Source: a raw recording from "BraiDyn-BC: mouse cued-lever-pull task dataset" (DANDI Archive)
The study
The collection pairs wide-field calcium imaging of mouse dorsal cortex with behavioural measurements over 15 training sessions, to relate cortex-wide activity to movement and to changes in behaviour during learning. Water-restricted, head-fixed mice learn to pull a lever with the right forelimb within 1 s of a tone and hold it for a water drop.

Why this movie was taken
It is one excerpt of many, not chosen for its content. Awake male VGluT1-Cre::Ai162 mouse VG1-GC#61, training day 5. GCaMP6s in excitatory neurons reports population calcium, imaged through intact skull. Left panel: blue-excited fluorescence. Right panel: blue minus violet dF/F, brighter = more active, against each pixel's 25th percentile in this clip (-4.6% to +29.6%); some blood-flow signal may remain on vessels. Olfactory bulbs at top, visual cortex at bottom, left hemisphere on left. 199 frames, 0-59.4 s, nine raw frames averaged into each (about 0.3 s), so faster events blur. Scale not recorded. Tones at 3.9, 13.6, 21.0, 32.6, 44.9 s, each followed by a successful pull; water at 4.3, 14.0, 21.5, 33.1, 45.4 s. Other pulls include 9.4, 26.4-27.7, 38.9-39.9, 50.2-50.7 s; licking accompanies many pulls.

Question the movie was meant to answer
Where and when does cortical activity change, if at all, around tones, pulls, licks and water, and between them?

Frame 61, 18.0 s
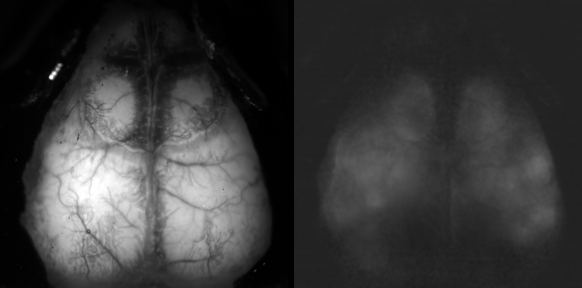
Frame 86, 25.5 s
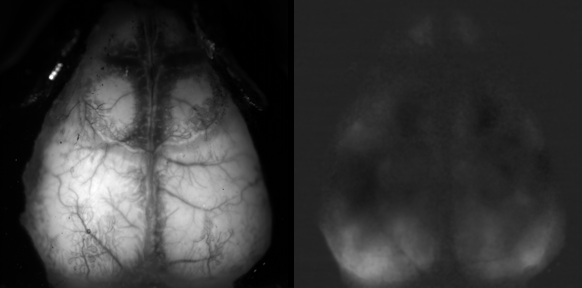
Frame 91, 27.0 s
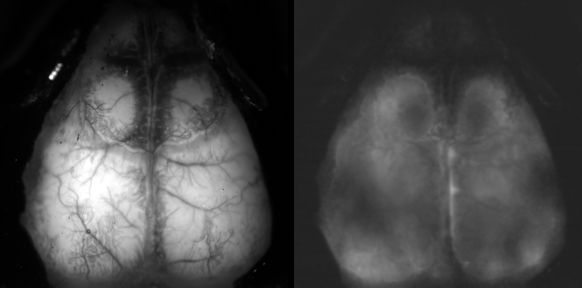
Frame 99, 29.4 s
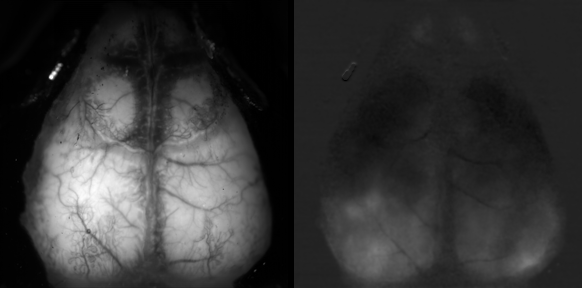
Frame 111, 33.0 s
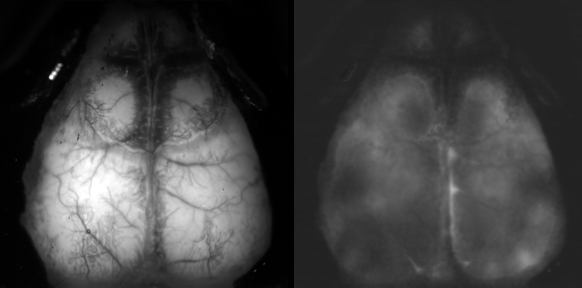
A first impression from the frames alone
A strong visual bout that lacks simultaneous medial patches. At 25.2 s left visual cortex is strongly active (about 20% near its peak by the earlier notes), yet the midline shows no paired medial patches like those at 2.4, 42.6 or 58.5 s. They appear only at 25.8-26.1 s, when visual activity has spread into medial posterior cortex and the lateral peaks are fading. On the right, the 25.2 s bout stays at the lateral edge. I infer that medial cortex is recruited by which visual territory is active, perhaps medial higher visual or peripheral visual field areas, not by visual amplitude. This would split visual bouts into at least two kinds.

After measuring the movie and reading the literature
Midline cortex skips one strong visual burst
In one mouse, cortex beside the midline rose with 30 of 31 strong one-hemisphere bursts in visual cortex but not with one burst confined to the back of the left visual cortex, which suggests, from that single exception, that where a burst falls matters as well as how strong it is.

In this awake mouse, visual cortex fires bursts between and during pulls, and cortex beside the midline usually rises with them. Picking every strong hemisphere-burst by one rule in two sessions, the same-side midline rose in 30 of 31. The exception is the left burst at 24.3-24.9 s: V1 +20.9%, midline -1.0%. A smaller burst at 42.6 s (V1 +11.8) raised the left midline by 3.6. Fixed-scale maps rule out display scaling; cortex shift was at most 0.06 px.

The absence needs qualifying. Background activity was decaying after pulls and licks, more steeply than in any of the other 30, and relative to lateral cortex the midline still rose 2.1. A model from V1 plus background over-predicts frames 82-84 (z -2.2, -3.3, -2.3), so something more than decay is likely, but no matched decline with an anterior burst exists to test this.

What also set this burst apart was place. Posterior V1 rose 27.9 but the anterior visual belt 1.5. Its anterior/V1 ratio, 0.07, is an outlier against 0.35-0.95. Pooled over both sessions the anterior belt predicts the midline better than V1 (R2 0.83 v 0.77; 14 of 20 time blocks) and removes most of the deficit; a fit made without this burst predicts 0.0 where V1 predicts +3.9.

Several measurements go the other way. In the main clip alone the anterior advantage is unreliable (5 of 10 blocks); it holds on day 2 (9 of 10) and in mouse #78 (8 of 10) but not mouse #124 (5 of 10). AM and posteromedial ROIs predict best or near best (0.89, 0.84), which favours the reader's medial idea in general; yet in this burst posteromedial cortex rose 9.4 with no patch, and AM over-predicts too. The later midline rise at 25.8-26.1 s came as left posteromedial activity had halved and just before a pull.

So the reader's observation stands and amplitude alone is not the rule; territory is a reasonable but single-event inference, and two kinds of burst are not shown. Averaging nine frames, 8-bit rendering, the within-clip baseline and a one-minute excerpt could blur timing, exaggerate rarity and let background decay pass for suppression; they are unlikely to create the spatial pattern. Violet subtraction is also an unlikely cause: the blue-only map likewise lacks a patch.

The source passages read do not report this. The nearest paper, PMC13181125, already links anterior retrosplenial cortex with VISam and lower field; only the spontaneous instance is left. Retinotopy, eye video and full-rate data would decide.

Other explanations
1. Masking or state (about 0.3): the burst rode on post-pull, post-lick decay, so a midline increment was cancelled or the midline was refractory. For: midline minus lateral rose +2.1 and the fall of lateral cortex (-3.0) was the steepest of the 31; AM-based prediction still leaves a deficit. Against: with lateral background as a regressor V1 still over-predicts (z to -3.3); patches arose at 2.4 and 58.5 s with lateral cortex falling 0.8 to 2.8. No equally steep decline with a strong anterior burst exists here, so the deciding test could not be run.
2. Bilaterality (about 0.07): patches need both hemispheres. For: in quiet frames of the main clip right visual signal explains more midline variance than left (0.72 v 0.56), and left-only frame 8 gave only +1.2. Against: day 2 left-dominant 42.0 s burst gave left +5.1, right +1.7.
3. Behaviour or eye movements drive patches separately (about 0.1): the 25.8-26.1 s rise precedes a pull by 0.3-0.6 s; other pull onsets show no consistent isolated midline pair. Eye video unavailable.
4. Reader's medial higher visual or peripheral-field territory: supported by the overall ranking of AM and posteromedial ROIs, contradicted by posteromedial cortex in this very burst; scatter from V1 may inflate that ROI. Visual field untested.
5. Artefact of motion, saturation, display or scatter (under 0.05); visual and midline signals are separated by a trough (6.9, 3.3, 6.8 down column x=139, frames 9-8).
6. Two discrete kinds of burst: not shown; anterior/V1 ratios are graded (0.35-0.95) plus one outlier.

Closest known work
Nearest: PMC13181125 (opened, passages): anterior retrosplenial cortex receives preferential VISam and VISpor input and prefers nasal lower field; posterior retrosplenial is linked to VISpm and prefers nasal upper field. Same: anterior-visual/anterior-midline pairing. Differs: tracing and evoked mapping. What is left as new is only an instance in spontaneous, awake bursts: one strong posterior burst without a midline rise.
PMC5218535 (opened, passages): lower field in anterior patches, upper in posterior, AM lower field, maps extending into retrosplenial cortex; no burst analysis.
PMC7366664 (opened, passages): anterior V1/lower field favours coherent motion; notes PM, AL, AM connect with retrosplenial and cingulate. Evoked only.
PMC12894671 (opened, passages): V1 5-Hz bouts accompanied by retrosplenial bouts in awake mice, voltage imaging. Same: V1-midline co-activation. Differs: faster; no split by V1 territory in passages read.
PMC6510533 (opened, passages): ongoing activity largely bilateral near midline, less in monocular V1; no midline-patch dissociation.
PMC11116703, PMC10203190 (search results only): retrosplenial network contribution; V1 inputs to motor-projecting extrastriate areas.

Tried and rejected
Rejected: display scaling; motion and saturation; scatter as the whole cause of patches; pure V1 amplitude for this burst; bilaterality as a requirement. Weakened by the final check: my anterior-only account, because AM and posteromedial ROIs predict at least as well overall and the main clip alone does not separate anterior from V1. Uninformative: anaesthetised left-eye flashes, three inconsistent maps dominated by global waves. Not carried through: burst counting in the other two mice, where ROIs were placed by eye (maps a check, regressions). Literature: 10 searches returned no report of this split.

